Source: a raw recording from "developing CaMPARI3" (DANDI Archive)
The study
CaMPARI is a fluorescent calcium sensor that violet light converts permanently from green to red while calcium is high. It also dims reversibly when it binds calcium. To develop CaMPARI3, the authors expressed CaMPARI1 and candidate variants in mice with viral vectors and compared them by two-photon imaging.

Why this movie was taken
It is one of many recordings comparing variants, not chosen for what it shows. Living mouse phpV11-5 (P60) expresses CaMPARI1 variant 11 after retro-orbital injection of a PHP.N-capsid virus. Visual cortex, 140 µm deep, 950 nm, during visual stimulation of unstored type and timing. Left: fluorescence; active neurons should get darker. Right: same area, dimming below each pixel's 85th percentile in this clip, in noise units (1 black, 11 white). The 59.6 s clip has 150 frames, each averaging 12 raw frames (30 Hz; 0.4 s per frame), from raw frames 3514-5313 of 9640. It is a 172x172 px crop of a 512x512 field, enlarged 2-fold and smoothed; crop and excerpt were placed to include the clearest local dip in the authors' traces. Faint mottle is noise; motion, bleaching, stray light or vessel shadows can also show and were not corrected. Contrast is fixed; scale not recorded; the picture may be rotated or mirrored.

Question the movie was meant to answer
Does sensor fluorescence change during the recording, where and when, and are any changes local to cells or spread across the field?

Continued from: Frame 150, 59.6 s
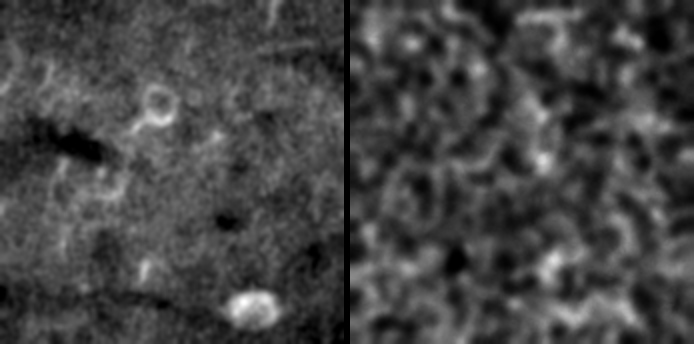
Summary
Neurons in the visual cortex of this mouse carry CaMPARI1 variant 11, which dims when firing lets calcium in and calmodulin binds its peptide. Pumps and exchangers then remove the calcium, and the sensor brightens again.

Two neurons showed this cycle. One, barely distinguishable from the neuropil at rest, began to dim clearly at 16.4 s and was at the top of the map's range at 16.8 to 17.2 s, its soma about 14% darker than its surroundings. It had recovered halfway by 18.4 s and was back to background by 20.0 s, as expected after a burst of spikes. It probably responded again, more weakly (about 5%), from 34.4 to 37 s. The ring-shaped neuron, with sensor in its cytoplasm and not its nucleus, dimmed by about 8%, most at 26.0 s, and recovered by 28.4 s.

The whole field had weaker dips of a few percent, near 6, 17, 26, 29, 32, 34 to 37, 40 to 44, 50, 56 and 58 to 59.6 s. Most recovered, but onto a falling level: the field lost about 6% over the clip, so the dimming map grows hazier and never clears after about 46 s. The bright filled cell gave no convincing response.

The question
The movie answers this partly. Fluorescence does change, and the clearest change is local: one soma darkens strongly from 16.4 to 17.6 s, best seen at 17.2 s, while the tissue around it dips by only 3 to 4% and the ring-shaped neuron by no more than that. A second local response, in the ring-shaped neuron, is convincing but weaker (25.2 to 27.2 s), and a third, in the first neuron, is probable (34.4 to 37 s). Their recovery argues against bleaching and permanent photoconversion.

Changes also spread across the field, for example at 5.2 to 6.4, 16.4 to 17.2, 44.0 to 44.4 and 57.6 to 59.6 s. Their cause is unresolved. They dim all parts of the field, bright and dark, by broadly similar fractions, and the fine structure hardly changes with them, which favours blood volume or a change in light over movement, without excluding shared calcium. The slow decline may be bleaching or drift. Without stimulus times, no change can be called visually evoked, and one clip cannot rank this variant.

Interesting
1. The strongest responder was nearly invisible at rest, whereas the brightest cell stayed quiet. Resting brightness may reflect expression more than activity. The filled cell could be silent, or overloaded with sensor: neurons with the related calmodulin-based sensor GCaMP in their nucleus show abnormal calcium activity [PMC9699699]. I am confident of the contrast, not its cause. A nuclear marker, an expression reference and a calcium-independent label would test it, ideally with electrical recording.

2. The field-wide dips recur every several seconds throughout the clip, and all three somatic responses fell within one. They might be stimulus-locked input or brain-state fluctuations, but calcium-insensitive GFP in mouse cortex also changes brightness under two-photon imaging through blood absorption, and dims during drifting gratings [PMC12119086]. I am fairly sure they recur but unsure that they are calcium, and three coincidences could be chance. Stimulus timestamps, a calcium-insensitive second fluorophore, a laser-power record and vessel diameter would separate these.

3. A faint streak of dimming leaves the strong responder's soma at 16.4 to 17.2 s. It is probably a dendrite sharing the signal, perhaps through back-propagating spikes, but confidence is low. Faster, higher-magnification imaging of that process, with a structural dye, could confirm it and time its calcium against the soma's.

